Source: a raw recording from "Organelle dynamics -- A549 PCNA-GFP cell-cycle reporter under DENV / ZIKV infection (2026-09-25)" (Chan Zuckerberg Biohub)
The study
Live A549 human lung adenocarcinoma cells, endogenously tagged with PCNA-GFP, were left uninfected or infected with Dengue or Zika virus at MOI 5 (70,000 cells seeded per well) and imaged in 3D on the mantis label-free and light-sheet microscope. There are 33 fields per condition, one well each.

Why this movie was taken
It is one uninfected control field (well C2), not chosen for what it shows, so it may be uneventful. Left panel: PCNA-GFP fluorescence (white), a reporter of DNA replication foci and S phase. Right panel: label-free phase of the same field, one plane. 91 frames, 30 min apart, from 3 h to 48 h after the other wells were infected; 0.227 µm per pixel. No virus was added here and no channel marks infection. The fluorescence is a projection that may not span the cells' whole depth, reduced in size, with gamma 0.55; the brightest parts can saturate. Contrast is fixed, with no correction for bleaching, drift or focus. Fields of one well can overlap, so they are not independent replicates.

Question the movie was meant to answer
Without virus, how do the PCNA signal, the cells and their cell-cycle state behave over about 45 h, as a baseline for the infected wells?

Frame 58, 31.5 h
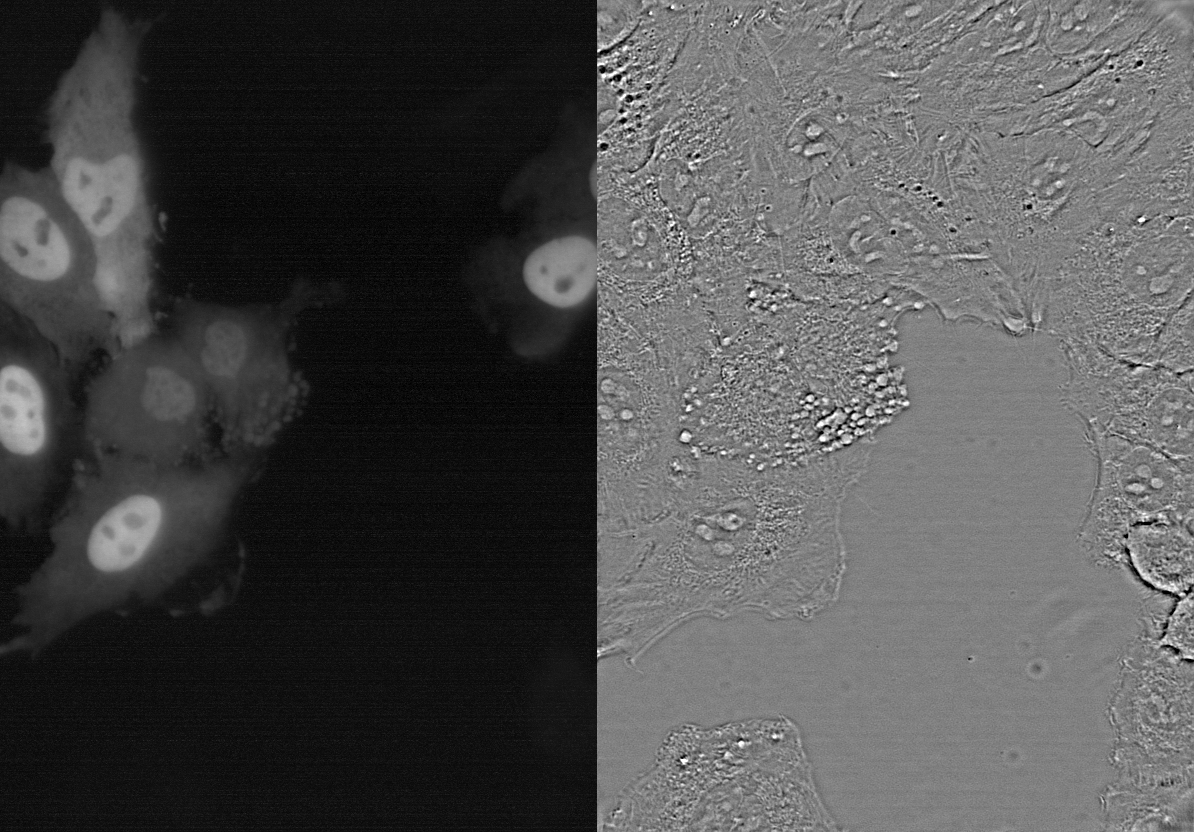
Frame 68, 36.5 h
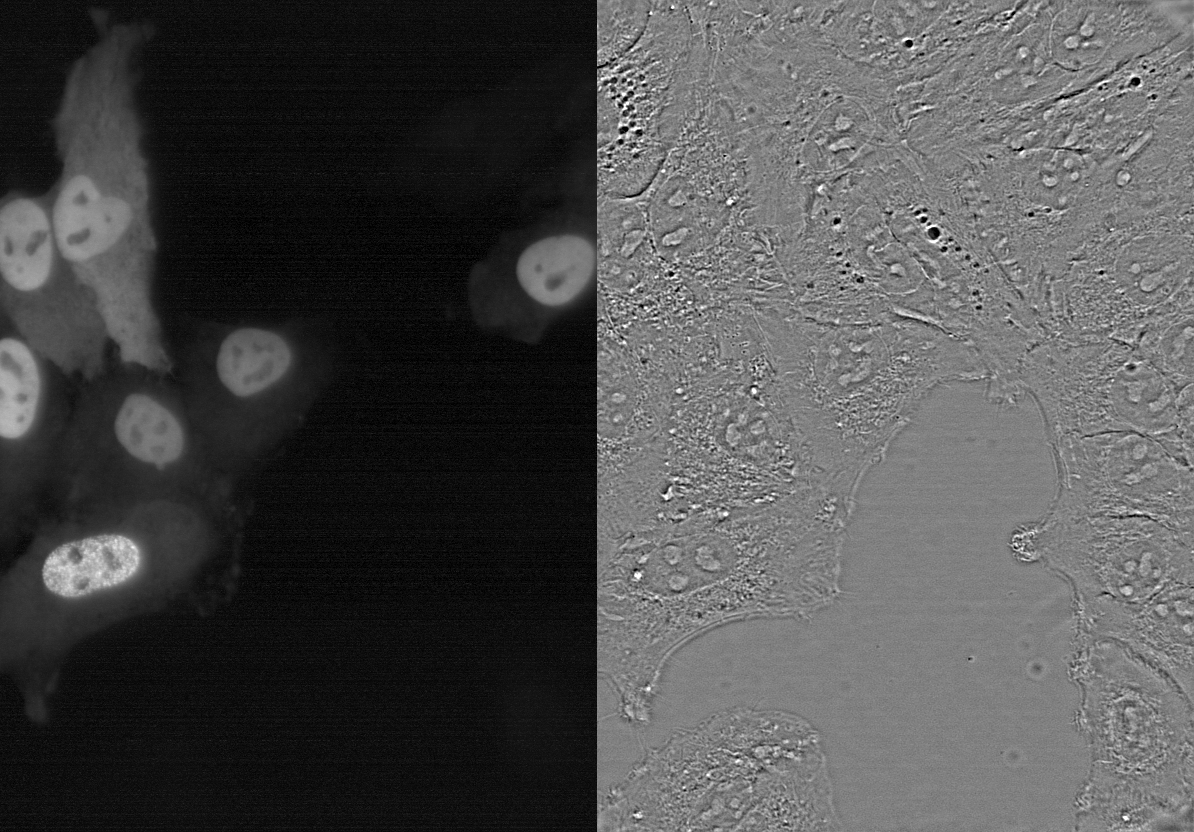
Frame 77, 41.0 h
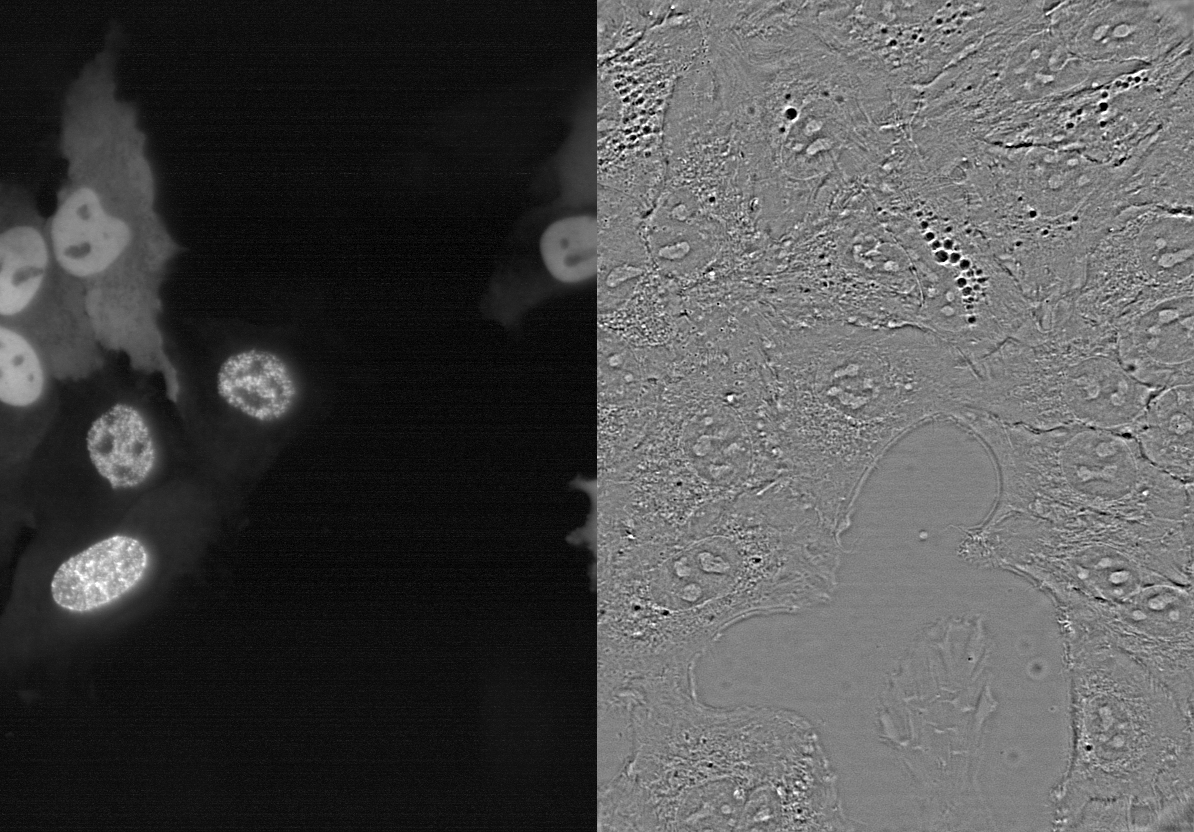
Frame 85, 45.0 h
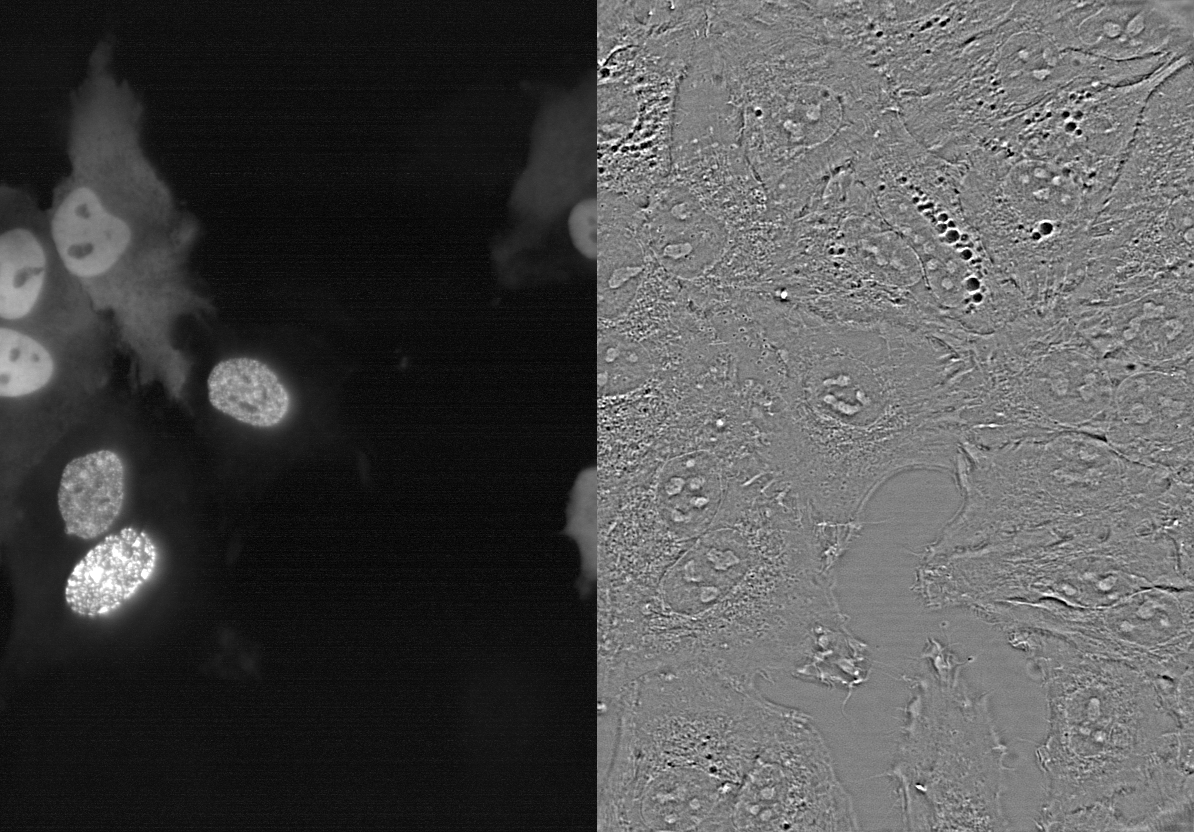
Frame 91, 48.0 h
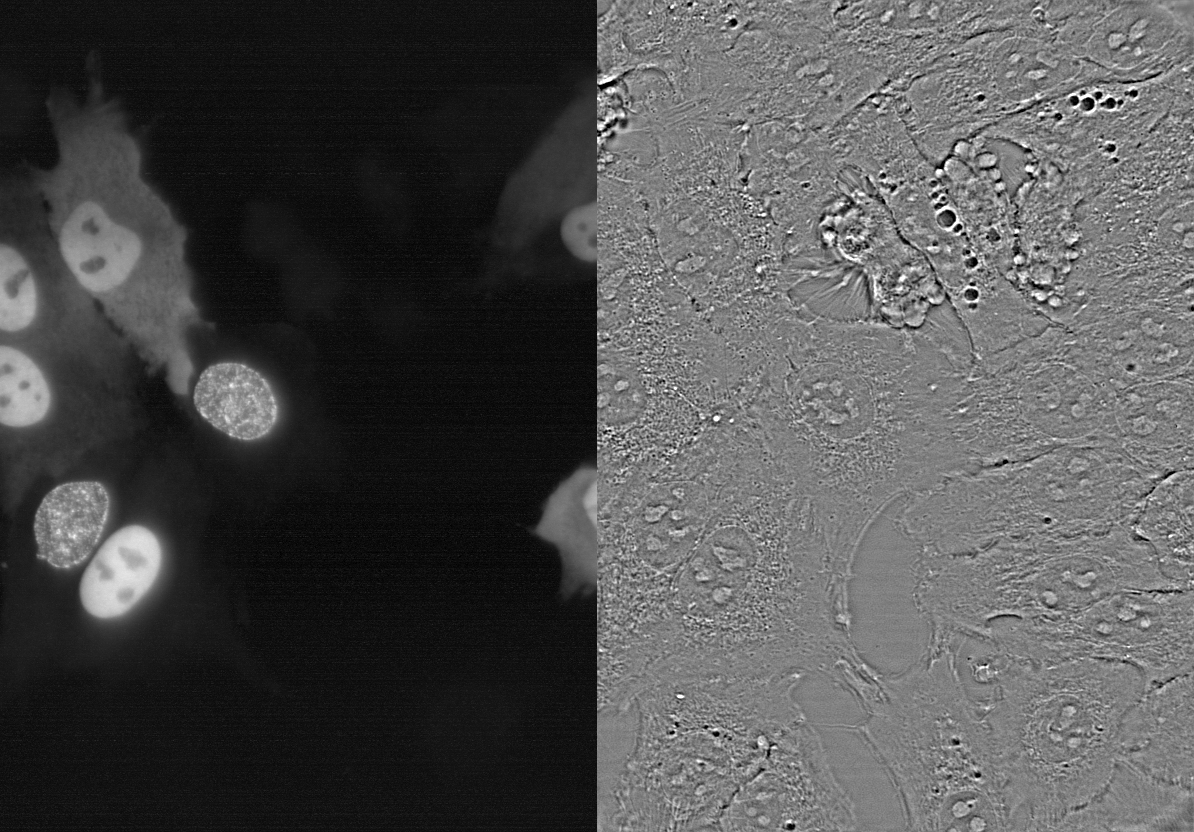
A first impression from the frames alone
Dark round droplets appear late and build into a stationary string of beads in uninfected cells. The notes do not mention this. In phase, a few small dark spheres are clear by 32.5 to 33.5 h. They enlarge and multiply into a line of roughly ten beads by 39 to 41 h and stay in nearly the same place to 48.0 h while neighbours migrate and divide beside them. Similar dark dots spread through other cells late in the movie. Dark polarity alone does not identify them. Guesses: lipid droplets or lamellar-body-like organelles accumulating as A549 cells crowd or medium ages, vacuoles lined up in a narrow cell process, or fluid pockets along a cell border. Flaviviruses are known to interact with lipid droplets, so a spontaneous rise without virus matters as a baseline.

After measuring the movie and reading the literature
Round dark droplets build up in uninfected cells
In all four uninfected fields examined (one well), some lung cancer cells fill with round dark droplets beside the nucleus during the second day; they look like stored fat, but no dye or depth measurement was available to show what they are or what triggers them.

What these bodies are is not tested: no lipid dye and no depth stack were available, and their dark polarity, where dense nucleoli are bright, counts against lipid on the plainest reading.

What is seen is a real build-up. In the main field larger dark beads are nearly absent to 28 h, reach 9 per frame at 30-33 h and about 30 after 39 h, a 13-fold rise per cell area against no change in bright blobs. All 4 of 4 control fields rise 10 to 16-fold, each more than its bright-blob control, but they share one well. The Dengue field also rises more than its control; the Zika field does not (2.4 against 2.3). Only a minority of cells is involved: 1 to 6 bead clusters per control field at 48 h, and none at 3 h.

The single string grows from 5 detected beads at 31.5 h to 22 by 42.5-45 h, then has fewer and larger ones. It lies along one nucleus and shifts by several micrometres, so "stationary" is too strong. Elsewhere the same bodies form round packs beside nuclei, so its line shape is probably just packing in the space available.

Droplets are also not purely late. Small dark dots at 3 h fall over the first hours in 4 of 4 controls, but small bright dots fall as well, so I hold this loosely. Nor is onset fixed: control 0159 has many beads by 21-25 h.

Lipid droplets remain the best guess (0.65): compact, spherical, growing, perinuclear, and darker than a foam of water-looking vacuoles in the Dengue field at matched scale, 12 (n=24) against 48 (n=25). These are repeated views of one string and one foam patch, and the grey scale clips at zero. A strong refractor can appear dark through depth or reconstruction, and polarity of vesicles is known to depend on optics, but that is inference here. Fluid vacuoles keep 0.24.

Could the display have produced it? The phase panel is one plane of a filtered reconstruction with clipped contrast. It can set polarity, hide droplets at other depths and cause flicker, as at frames 52-56. It is unlikely to create beads that grow for hours while medium noise and bright blobs hold steady in this field. The fluorescence projection plays no part.

Lipid inclusions growing with culture time are reported for uninfected A549 over days 7 to 25, and static culture stores triacylglycerols. What is left is a live 45 h instance. The trigger is untested; one control already 86% covered at 3 h showed beads only after about 34 h, hinting that cover alone is not enough. Counts of droplets in the infected wells need time-matched controls.

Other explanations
Low-index fluid vacuoles (endosomal or macropinocytic), 0.24. For: the dark polarity, and fewer, larger beads late, which fusion of any vesicle could give. Against: darker than the foam patch at matched size.
Lamellar bodies or lysosome-related organelles, 0.07. For: A549 can make them. Against: 3 µm smooth beads are large; PMC5085087 saw uniform lipid bodies without multilamellar bodies at day 11 and multilamellar bodies at day 21.
Fluid pockets along a border or narrow process, 0.01. Against: beads lie beside the nucleus inside the cell outline; borders are thin dark lines.
Focus or display artefact as the whole cause, 0.03. Against: bright-blob control flat in main and falling in 0159, medium noise steady. For a contribution: in 0027 and 0070 bright blobs and overall contrast also rise, and counts flicker at frames 52-56.
Floating debris, under 0.01: beads grow in place beside a nucleus.
Trigger rivals, none tested: time or spent medium, crowding, light exposure, cell-cycle state. In the main movie cell cover and time rise together. Control 0027 was 86% covered at 3 h yet its beads rose only after about 34 h, which is one field against cover alone.

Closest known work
Nearest, opened: PMC5085087, A549 in Ham's F12 up to 25 days, Oil Red O and TEM. Same: lipid inclusions increase in number and size with culture time without virus. Differs: days 7 to 25, medium changed, fixed and stained. Left as new: only the live, unstained course within 45 h in this dataset.
PMC13116223 (opened): prolonged static A549 culture accumulates free fatty acids, triacylglycerols and sterol esters. Same kind of change; biochemistry over 25 days, no live droplets.
PMC6922317 (opened): refractive-index imaging of droplet growth in live cells after oleate, checked with Bodipy. Live label-free readout of the same kind; fed with oleate, and identified, unlike here.
PMC11496782 (opened): phase contrast with organelle markers in Vero; some vesicles are bright with dark edges with one phase objective and black with another. Shows polarity depends on optics; a different method, so only suggestive.
Abstract only: PMC9137419 and PMC10761718, acidity and cell-cycle arrest induce lipid droplets; PMC2760139 and PMC7662613, flaviviruses and lipid droplets.

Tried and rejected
First detector run returned nothing, apparently a timeout; rerun on every third frame.
Measurements against my reading: Zika 0221 rise no greater than bright blobs (2.4 / 2.3); bright blobs rise 2.7 and 4.1-fold in controls 0027 and 0070; beads are dark where dense structures are bright; small bright dots fall early along with small dark ones, so early loss is only partly specific; the Dengue field shows almost no early fall (48 to 40); all-size dark counts in 0027 do not fall early (181, 192, 176, 173); in control 0159 bead count and clusters rose earlier, by 21-25.5 h, so onset is not a fixed 30 h; Dengue and Zika fields hold beads of similar darkness to the main string (Dengue frame 90), so the foam is not typical of that field.
Fluorescence at bead centres against a ring: main -0.5 ± 0.15 grey levels with one labelled case; uninformative.
Rejected: focus as whole cause, debris, border pocket. Not made: infected against control comparison.

